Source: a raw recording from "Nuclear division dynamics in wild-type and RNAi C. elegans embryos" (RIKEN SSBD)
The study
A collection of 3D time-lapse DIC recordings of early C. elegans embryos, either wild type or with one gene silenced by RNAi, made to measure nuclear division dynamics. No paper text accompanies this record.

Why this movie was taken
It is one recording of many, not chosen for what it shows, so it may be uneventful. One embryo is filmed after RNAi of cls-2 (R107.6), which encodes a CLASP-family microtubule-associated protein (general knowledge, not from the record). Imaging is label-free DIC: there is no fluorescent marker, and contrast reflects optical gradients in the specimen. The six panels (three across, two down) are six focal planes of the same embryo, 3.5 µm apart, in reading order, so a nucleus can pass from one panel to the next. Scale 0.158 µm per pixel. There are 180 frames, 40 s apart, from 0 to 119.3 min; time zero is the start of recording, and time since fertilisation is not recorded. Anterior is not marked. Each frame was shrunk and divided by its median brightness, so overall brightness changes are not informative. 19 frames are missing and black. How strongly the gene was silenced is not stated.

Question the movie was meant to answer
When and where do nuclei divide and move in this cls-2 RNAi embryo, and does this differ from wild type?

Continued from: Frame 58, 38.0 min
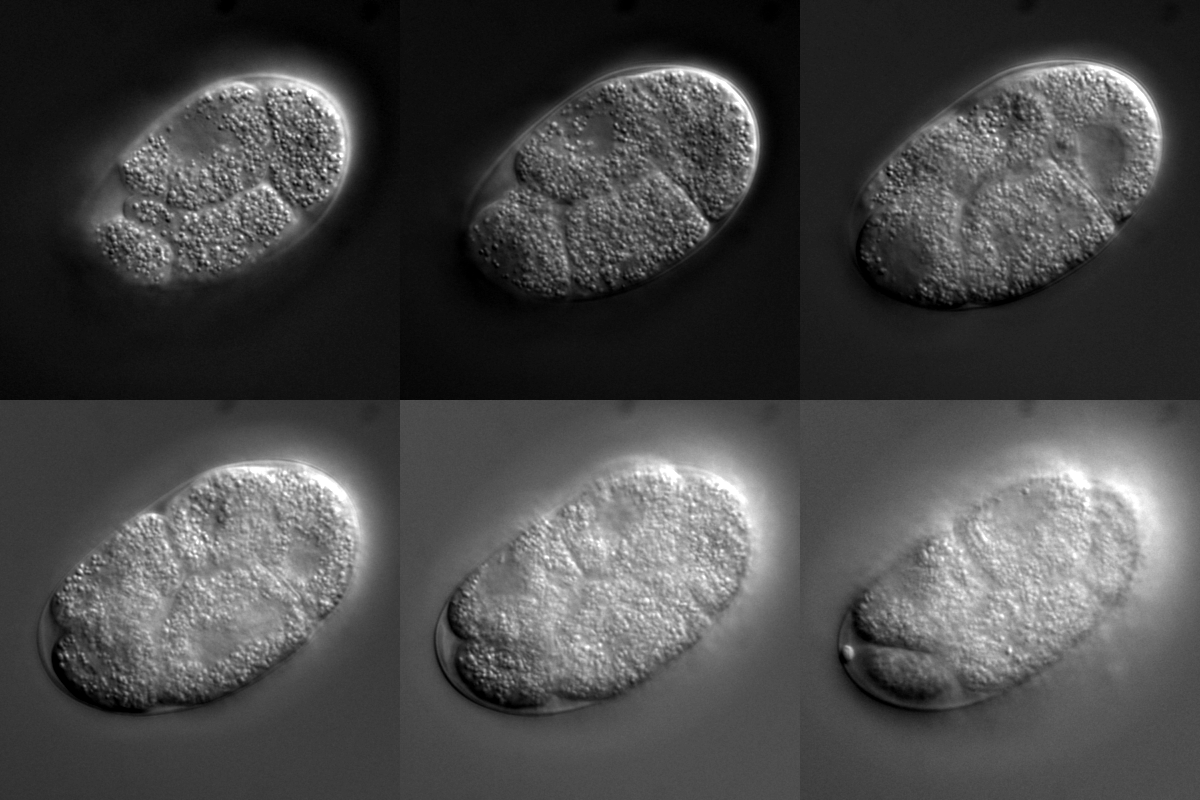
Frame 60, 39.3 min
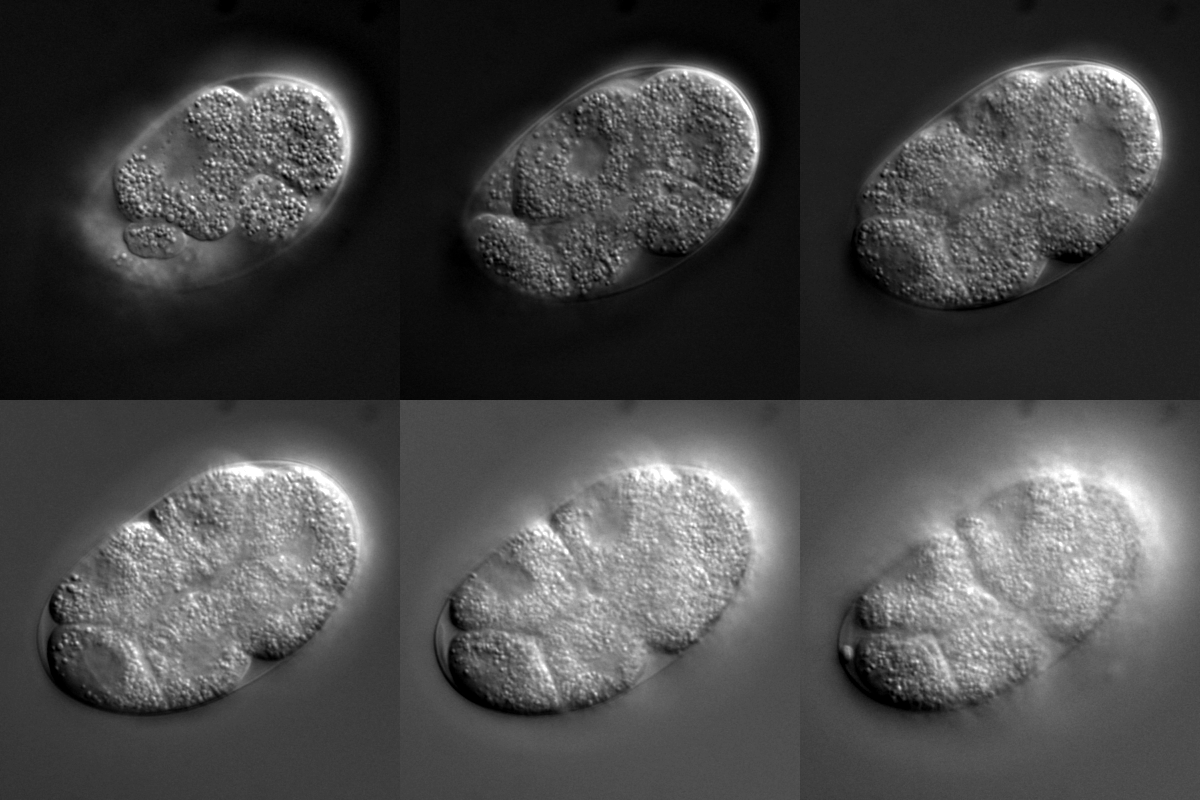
EMS has entered cytokinesis. Its free outer surface is smooth at 38.7 min, but by 39.3 min a deep cleft opens from the ventral side, separating presumed MS anteriorly from E beside P2. The inner end of the furrow is unresolved, so abscission cannot be judged. This cut across the long axis confirms the spindle orientation inferred earlier, as expected in wild type where P2 signals through Wnt and Src. E extends into the shallowest plane while most of MS has withdrawn from it, so the division is also tilted.

Both AB daughters now appear to have divided. Two lobes with clear nuclear areas lie on either side of ABa's anterior cleft, and smooth areas at separate depths mark the probable ABp daughters. The shallower of these lies slightly more anterior, supporting the chiral skew if the first panel is nearest the viewer.

P2 keeps a large nuclear disc, so it still divides last. No extra nuclei are obvious, though the newly forming ones are too indistinct to assess segregation.

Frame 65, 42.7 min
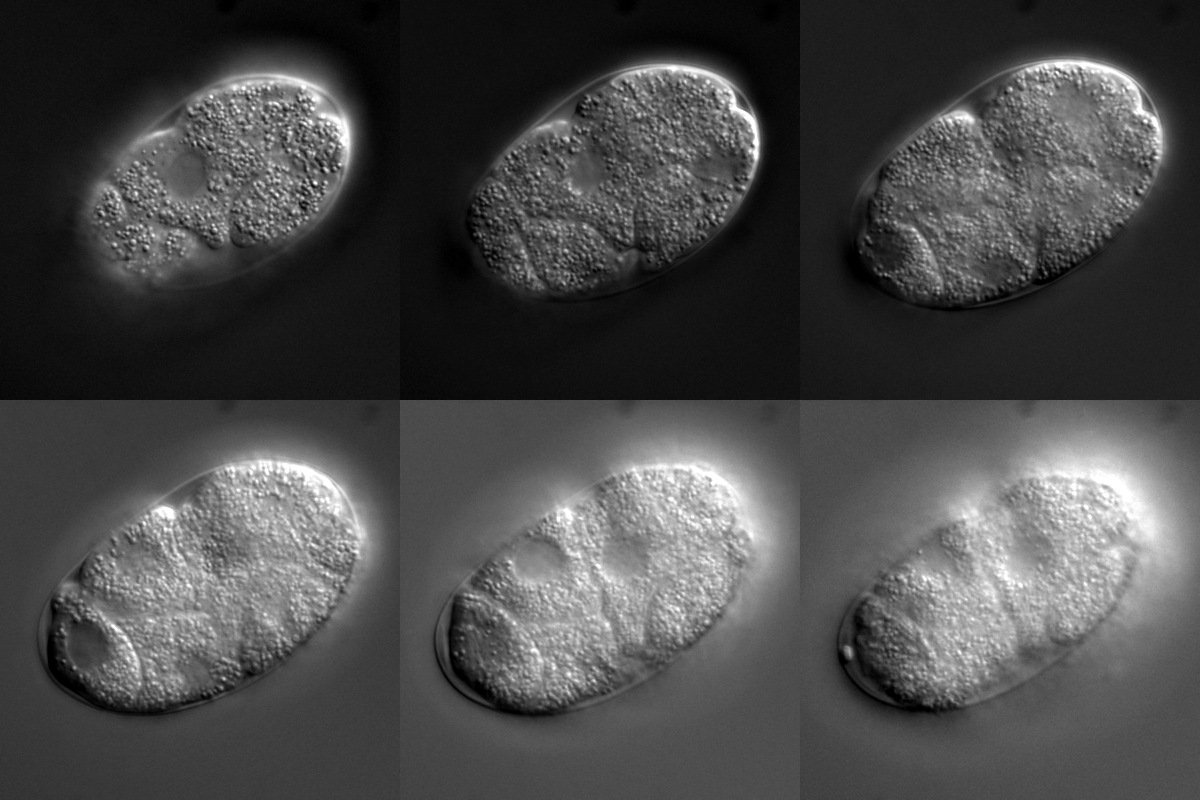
P2 has now begun cytokinesis, the last of the four cells to do so. Its nuclear disc is still visible at 40.0 min and has become a diffuse granule-poor zone by 41.3 min, probably the spindle. By 42.7 min a new notch cuts the posterior surface in the three shallower planes. It lies well away from the P2–E border, so it is probably P2's own furrow, separating presumed C dorsally from P3 beside E. It is one-sided and incomplete here. P2 starts roughly three minutes after EMS, so the AB daughters–EMS–P2 order is preserved.

The AB granddaughters are rebuilding their nuclei: four smooth discs now sit at different depths, two from ABa and two from ABp, confirming that both parents divided. MS and E press together and their cleft closes, as does ABa's anterior cleft, probably through falling cortical tension and adhesion. The single main discs argue against gross missegregation, but DIC cannot exclude aneuploidy.

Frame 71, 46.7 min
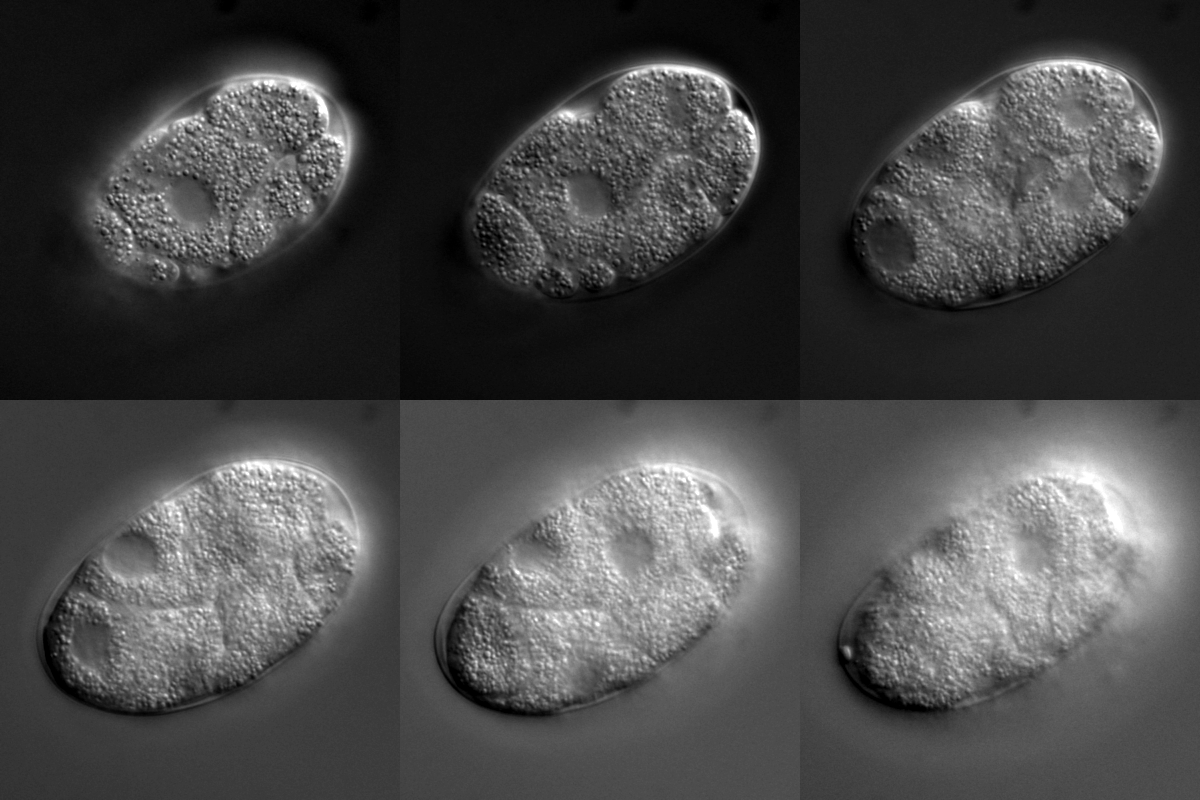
P2 has completed its cleavage, giving the expected eight-cell stage. Its notch became a continuous border in the shallow planes by 44.0 min. A gap between the posterior cells widened there at 45.3 min, then narrowed by 46.7 min as they pressed together. Presumed P3 is a small, slender cell at the posterior end and presumed C is larger. This fits wild-type asymmetric germline division, though a few planes cannot give volumes.

Smooth nuclear discs now appear in presumed C, P3 and E, consistent with envelope reassembly and import-driven growth. None has obvious extra nuclei; MS's nucleus is not confidently resolved.

The shallower ABp daughter spreads ventrally, its nucleus moving about 4 µm, as MS withdraws from that level. Cortical flow and changing contacts probably contribute, a movement resembling wild-type chiral rearrangement. Small granular lobes persist along the ventral-anterior margin, probably blebs where cortex has detached from membrane. Their owner is unclear, and nothing here ties them to CLS-2 loss.

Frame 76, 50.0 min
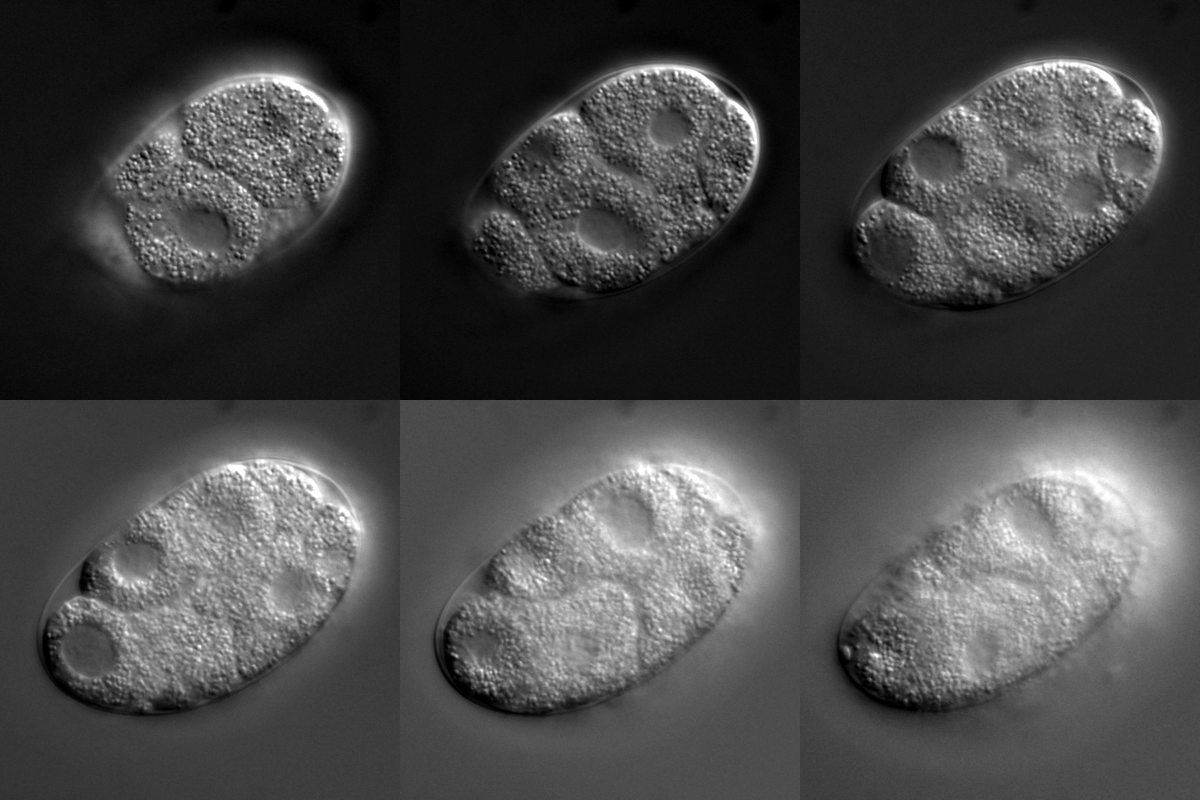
The eight cells remain in interphase or early prophase, enlarging their nuclei and exchanging neighbours before the next round. The ABp daughters move oppositely: the shallow one's nucleus shifts about 5 µm, almost purely ventrally, while the deep one's moves a shorter distance dorsally. This tilts the pair further, as in wild-type chiral rearrangement, where actomyosin flow and changing adhesion drive the movement. The shallow nucleus also becomes oval, perhaps as separating centrosomes pull on its envelope, but its disc persists, so mitosis has not clearly begun.

C's nucleus rises to a shallower plane. MS now has a sharp convex border, and a smooth area in the two deepest planes is probably its previously unresolved nucleus. The ABa daughters bulge apart, reopening their anterior cleft from about 48 min. This suggests rising cortical tension or weakened contact, possibly ahead of mitosis, rather than another cytokinesis.

The ventral-anterior lobes shrink from two to one by 48.7 min and are no longer distinct by 50.0, so they were probably resorbed or displaced. No extra nuclei are obvious, but chromosome content remains untested.

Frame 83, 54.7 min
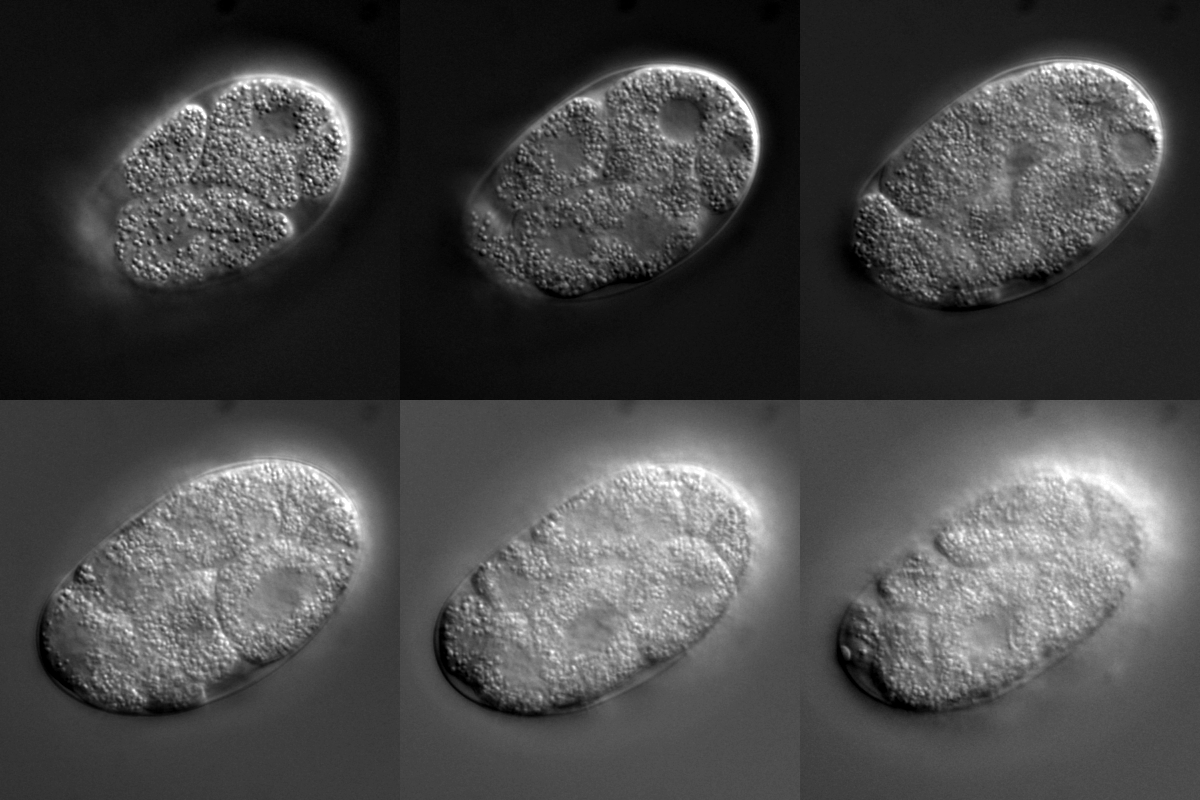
The four AB granddaughters have entered their next mitosis almost together, while E, MS, C and P3 stay in interphase or early prophase. The shallow ABp daughter still has a disc at 52.0 min, but by 54.0 min it has only a diffuse granule-poor zone, fitting envelope breakdown. By 54.7 min two clear areas lie toward opposite ends of this cell, probably spindle poles, and it has stretched along the ventral side toward the posterior. Its deep sister also lengthens around a clear band, and both ABa discs fade by 54.0 min. No furrow is evident.

Envelope loss comes roughly 17 minutes after the previous AB round, with AB still leading, as in wild type, where faster replication and stronger mitotic activators shorten the AB cycle.

C's nucleus rises further. E rounds up with a sharp border but keeps its disc, perhaps through rising cortical tension or pressure from stretching neighbours. The anterior cleft flattens in deeper planes, probably because the ABa daughters reshape during mitosis. Chromosome segregation remains unresolved.

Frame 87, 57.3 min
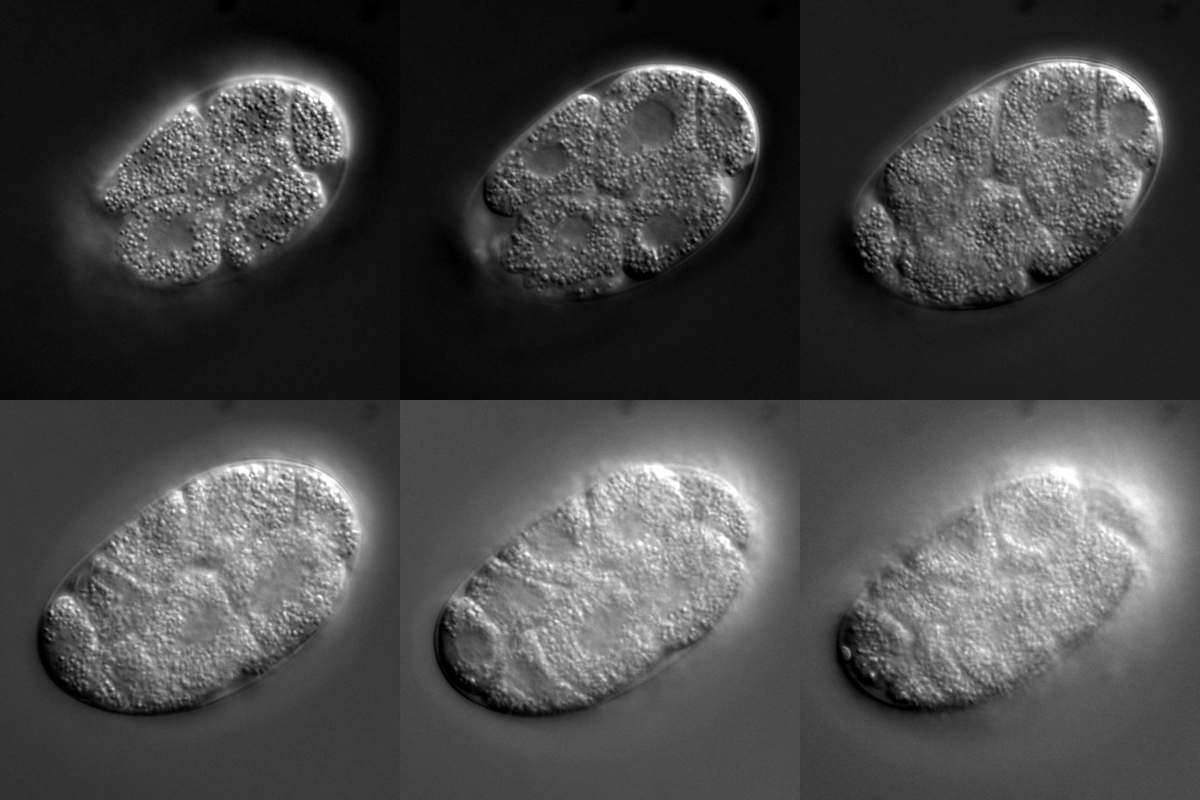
The four AB granddaughters have gone through cytokinesis almost together, bringing the embryo to about twelve cells. The shallow ABp daughter leads visibly: a notch opens in its ventral surface by 55.3 min, between the two presumed spindle poles, confirming that spindle's orientation. The furrow separates anterior and posterior daughters over the next minute or so. An anterior ABa descendant pinches off as a narrow lobe from 55.3 min, and a dorsal cleft deepens in the deeper planes from 56.0 min, probably dividing the deep ABp daughter.

New nuclei are already growing, with smooth discs in both shallow ABp products, one in a neighbouring ABa descendant and another at the anterior end by 57.3 min. Not all eight AB nuclei are resolved; those visible are single, giving no sign of gross missegregation.

E and MS now show more diffuse clear zones in place of crisp discs, so they may be entering mitosis, although tilt could blur them. C and P3 keep their discs, preserving the lineage order.

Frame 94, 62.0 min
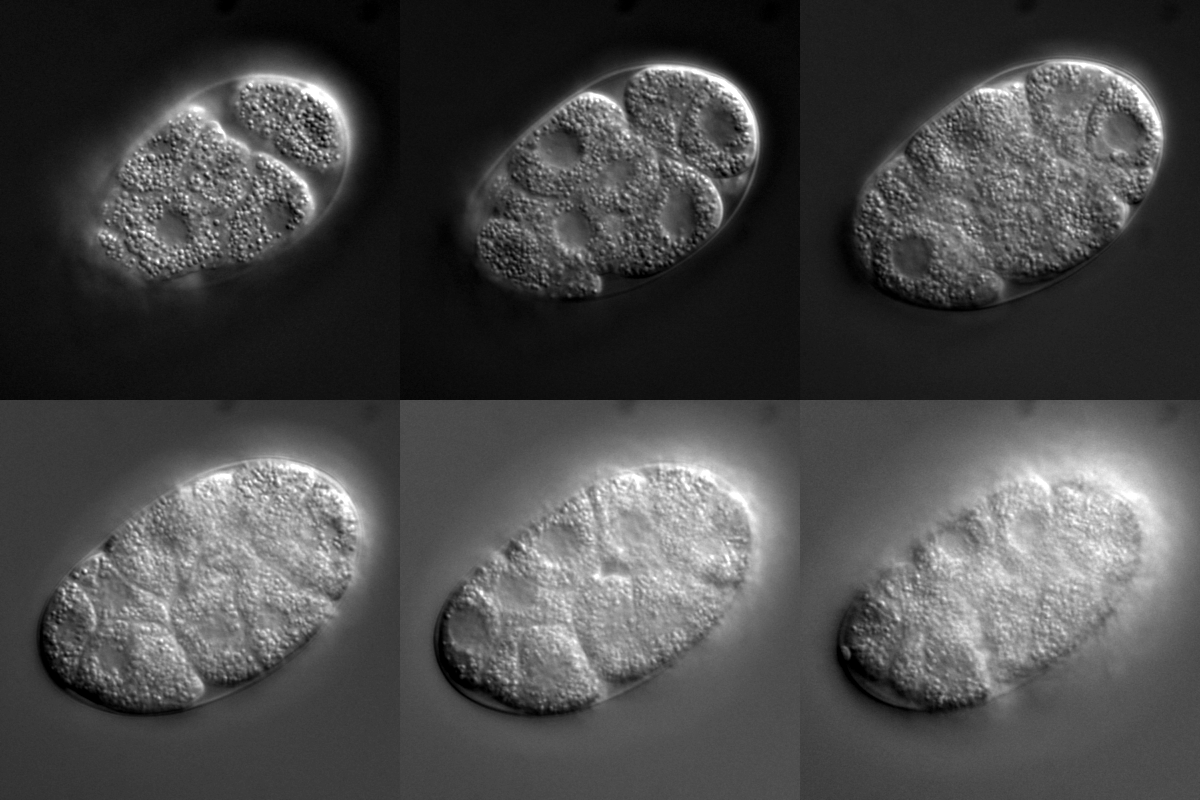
The slower lineages now complete their round. C keeps its disc until about 58.7 min and has only a diffuse granule-poor zone by 60.0, fitting envelope breakdown. By 61.3–62.0 min a cleft crosses its former territory in the shallow planes, with smooth areas on both sides, so C is probably cleaving.

EMS's daughters appear to divide too. A notch opens beside E at its posterior-ventral margin by 60.0 min, and by 61.3 a ventral cleft with a sharp curved border cuts across the region MS occupied. This supports the earlier suspicion of mitosis, though I cannot rank MS and E or confirm abscission.

P3 rounds up and its enlarged nucleus rises to a shallower plane, still intact, so the germline precursor remains last, as in wild type.

About eight discs at separate positions and depths are consistent with a full set of AB nuclei, and I see no obvious extra ones. This argues further against gross missegregation, but not against aneuploidy.

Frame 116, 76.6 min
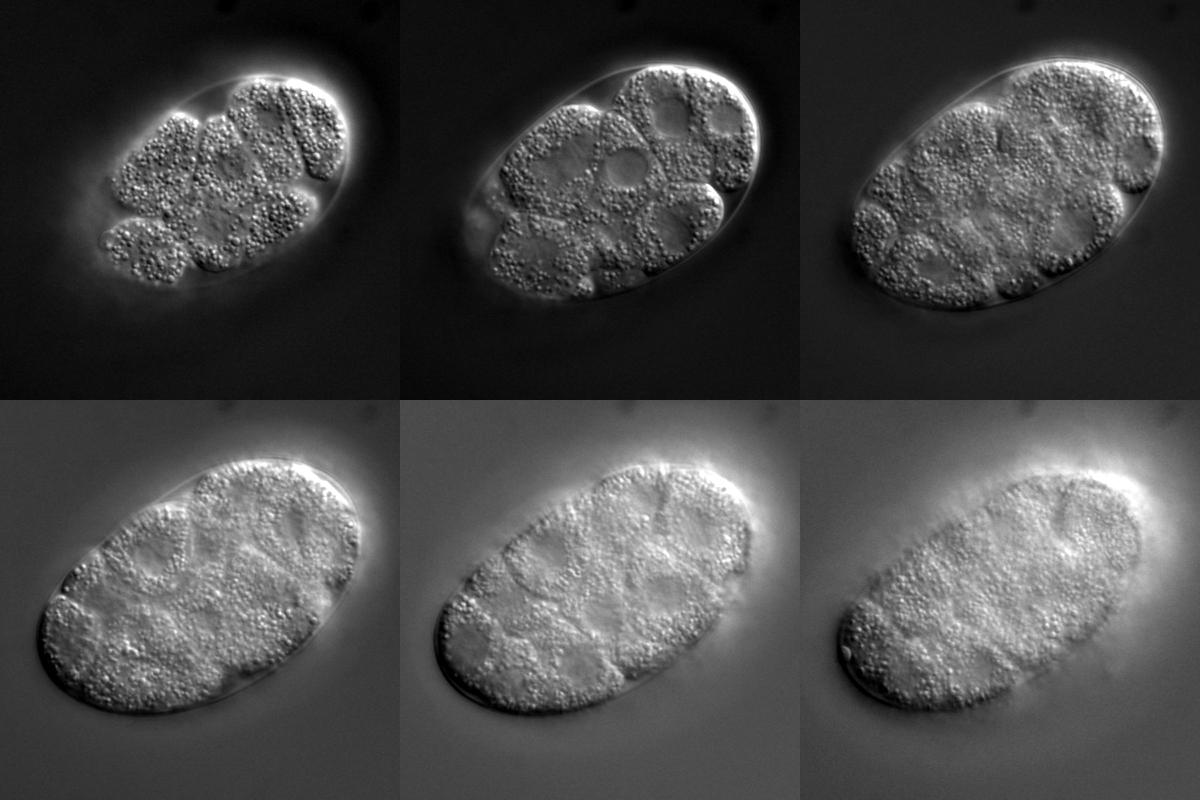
The germline precursor has now divided, and AB descendants have begun another mitotic round. P3's disc becomes diffuse by 64.6 min, and by 66.0 min a new cleft cuts the posterior end, probably separating P4 from D. Separate small discs on either side of it by about 68 min fit re-formed daughters. P3 therefore followed C by roughly five minutes, keeping the germline last and bringing the embryo to an expected sixteen cells, though not all are resolved.

The two presumed C daughters rebuild nuclei on either side of C's former cleft: one disc is recognisable by 62.7 min, the other in the shallower planes by 69, and both enlarge steadily. This confirms C's earlier division.

The AB nuclei enlarge until about 72 min. By 76.6 min the dorsal-anterior cell contains only an elongated granule-poor zone, probably its spindle. The anterior daughter of the shallow ABp cell has also lost its large disc, and a deep cleft beside its former position suggests cytokinesis. Envelope loss comes about 20 minutes after the previous AB round, consistent with normal cell-cycle lengthening. Both C daughters still hold crisp interphase discs, so AB again leads. No extra nuclei are obvious, but chromosome content remains unknown.

